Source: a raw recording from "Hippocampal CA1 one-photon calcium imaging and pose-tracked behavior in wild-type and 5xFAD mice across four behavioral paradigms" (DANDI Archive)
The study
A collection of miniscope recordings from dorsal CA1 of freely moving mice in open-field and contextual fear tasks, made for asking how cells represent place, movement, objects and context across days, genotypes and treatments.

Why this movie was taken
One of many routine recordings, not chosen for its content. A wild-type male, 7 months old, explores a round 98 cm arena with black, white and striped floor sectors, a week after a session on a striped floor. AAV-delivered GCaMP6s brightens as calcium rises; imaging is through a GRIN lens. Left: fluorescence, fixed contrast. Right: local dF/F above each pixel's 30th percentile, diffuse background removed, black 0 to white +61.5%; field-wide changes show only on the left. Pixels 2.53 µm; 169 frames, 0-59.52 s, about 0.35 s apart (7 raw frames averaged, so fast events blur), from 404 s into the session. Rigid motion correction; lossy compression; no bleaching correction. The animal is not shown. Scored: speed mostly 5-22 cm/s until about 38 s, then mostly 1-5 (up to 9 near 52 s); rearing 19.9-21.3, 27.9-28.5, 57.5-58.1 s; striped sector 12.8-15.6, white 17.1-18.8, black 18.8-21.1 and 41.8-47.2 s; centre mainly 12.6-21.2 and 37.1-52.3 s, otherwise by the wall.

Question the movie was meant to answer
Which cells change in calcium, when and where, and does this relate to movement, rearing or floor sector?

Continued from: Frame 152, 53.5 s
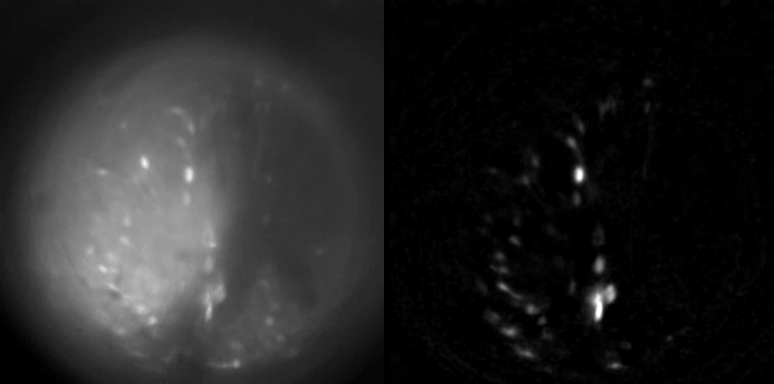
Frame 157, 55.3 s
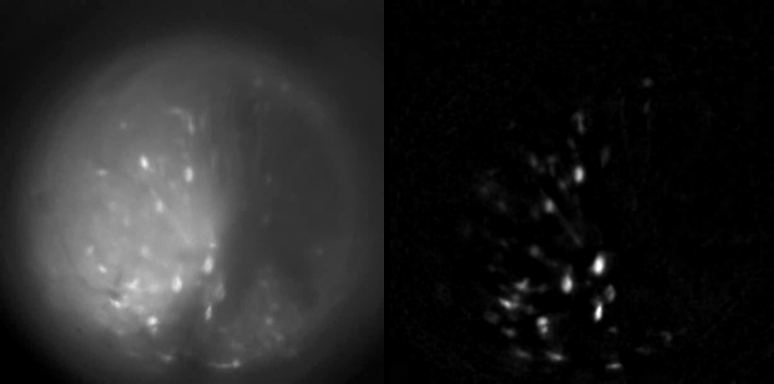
Border cells hand over again: the pair at the border's lower end clears its calcium while the compact border cell above it fires another strong burst. The pair holds near its peak to 53.9 s, then its haze and rounder member dim first, and the elongated body stays bright but shrinks. The compact cell, partly revived alongside the pair at 53.5-53.9 s, jumps to the display ceiling by 54.9 s, its third strong burst after those at 48.5 and 50.3 s. The convergence zone stays dark, strengthening the case for a separate soma. Having fired in the centre and now by the wall, this cell does not require a centre position.

The first border soma drops below the ceiling by 54.2 s and dims gradually, so its long firing has probably slowed or stopped.

In the lower dense tissue, a branched body flares at 54.6 s and fades, while two stacked bodies rise from 54.2 s and persist. By 55.3 s a soma near the border lights sharply, and another brightens with a long straight process toward the border along the shared diagonal, probably an apical dendrite invaded by spikes. These onsets precede the next rear (57.5 s).

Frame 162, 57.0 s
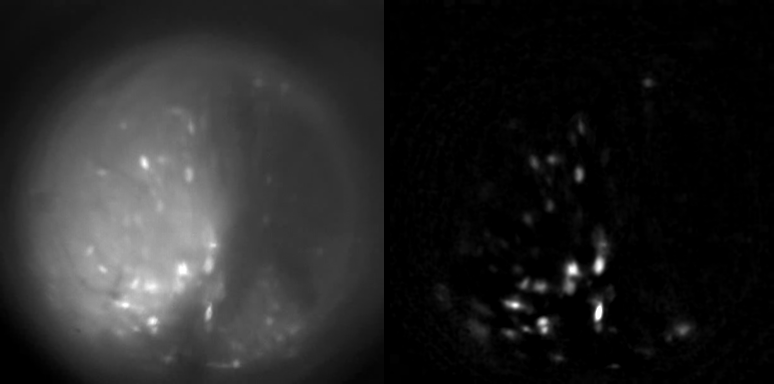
The lower border cells are firing again while the mouse is slow by the wall, but neighbours no longer fire together. The elongated body at the border's lower end returns to the display ceiling by 55.6-56.0 s and stays there, while its rounder neighbour keeps fading. They are therefore probably two separate cells with only partly shared drive. The compact border cell dims to 56.0 s, then brightens again by 56.7 s, suggesting another burst. This time haze rises in the convergence zone above it, so the two may not be fully independent, or out-of-focus neighbours fired.

The soma lit near the border at 55.3 s declines as an adjoining body flares to the ceiling at 56.7 s, a handover between touching cells. The diagonal process fades with its soma, its far end briefly blurring at 56.0 s as if calcium lingered distally or a deeper cell fired. The first border soma keeps clearing.

A source beyond the border appears by 57.0 s. All these onsets precede the rear at 57.5 s, so rearing itself did not start them.

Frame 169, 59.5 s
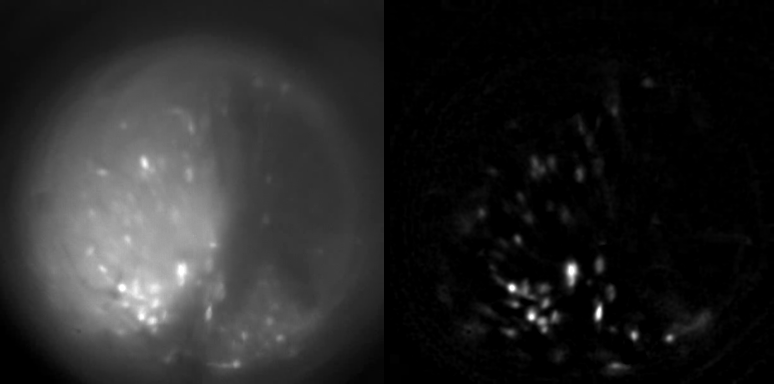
Firing recruits a few cells beyond the border around the rear (57.5-58.1 s), while the compact border cell and the haze above it clear calcium together. At 57.4 s, just before the rear, the rounder partner of the still-bright elongated border cell rises again, then fades over about two seconds. Its place and outline match the body that flared at 53.5 s, so the two cells still share some drive although only one stays active in between.

The soma at the ceiling at 56.7 s stays there to 59.5 s, so repeated firing is likely. At 58.1-58.8 s a body touching its lower side flares. This one sits slightly apart from the fading neighbour of 55.3 s and matches the lower border cell that fired at 6.4 s, so at least three touching cells take turns here.

Beyond the border, one compact source lights at 57.7 s and another by 58.1-58.8 s; both outlast the rear. A diagonal process, probably a dendrite, fills from 57.7 s and dims by 59.2 s. In the lower dense tissue, one body flares at 58.1 s and two others at 59.5 s, the latter after the rear.

Turnover thus persists to the end; some onsets coincide with rearing, but one rear cannot show tuning.

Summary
Dorsal CA1 kept a sparse active set that turned over within seconds. Most active cells are probably pyramidal neurons. Spiking admits calcium, GCaMP6s brightens within a frame or two, and the signal fades over a second or more, usually sooner in processes than in somata.

While the mouse moved mostly by the wall (0-12 s), small groups fired in succession. A row of neighbours lit at 12.4 s, just before centre and stripe entry, and several border and lower dense cells fired repeatedly through the white and black sectors until about 20.9 s. Back at the wall, new cells fired during a pause (24-26 s), three neighbouring somata burst as movement resumed (26.2 s), and a pair at the border's lower end flared (36.5 s).

During the slow second centre visit, one border soma burst from 40.4 s and stayed at or near the display ceiling for about 13 s, refiring in bouts. A second joined at 48.2 s. After centre exit a different lower pair burst (53.5 s). By 59.5 s the two long-firing upper somata had largely cleared, while lower dense-tissue cells and two lower border bodies stayed strongly active.

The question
Partly. The movie shows clearly which cells change and when, as the different active sets at 15.9, 38.3, 49.2 and 59.5 s illustrate. It does not show why.

Centre position has the best hint. One lower border soma fired in both centre visits (15.6-21 and 37.6-42.5 s) and was nearly dark by the wall, apart from fading just after the first visit. The first upper border soma was also lit in both, weakly then strongly, and spanned black entry and exit, so black floor alone does not explain it. The second upper soma fired by the wall at 3.9 s and in the centre at 48.2 s. With two visits, one of many cells could match by chance.

More of the field was active late, when the mouse was slow, but activity also rose with time. Speed and activity were unrelated within the moving and slow stretches taken separately, and in this mouse's session a week earlier. Many onsets preceded rears, and the rear scored at 19.9-21.3 s falls during fast running, so it is doubtful. The animal's path is not shown, so tuning remains untested.

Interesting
1. One border soma stayed at or near the ceiling from 40.4 to about 53.5 s, in bouts restarting at 42.2, 43.9 and 47.1 s. It could be a place cell firing while the mouse lingered, or an excitable cell. A week earlier, on a striped floor, what appears to be the same soma fired strongly with its lower neighbour while the mouse was slow by the wall, and another border cell held near the ceiling for about 9 s. Long firing is therefore not unique to it. Repeated firing is fairly certain; the cause is not. Test by comparing repeated visits and pauses elsewhere, using tracked position and unsaturated traces.

2. Its process's far end outshone the shaft at 47.5-48.2 s, then resolved into an oval rim that faded over several seconds. A third soma with a dark nucleus now looks at least as likely as a local dendritic spike, but confidence is low. Two-photon imaging of sparsely labelled cells would separate them.

3. Touching cells often fired together once and apart another time. The elongated and round bodies at the border's lower end burst jointly at 53.5 s, yet only the elongated one was strong at 18.4 and 56.0 s. This suggests partly shared drive, with moderate confidence. In two-photon work, neighbouring CA1 place cells had no more similar fields than distant ones (PMC12933062), so a shared place field should not be assumed. Test with source extraction, correlations across many crossings, and shuffled controls.

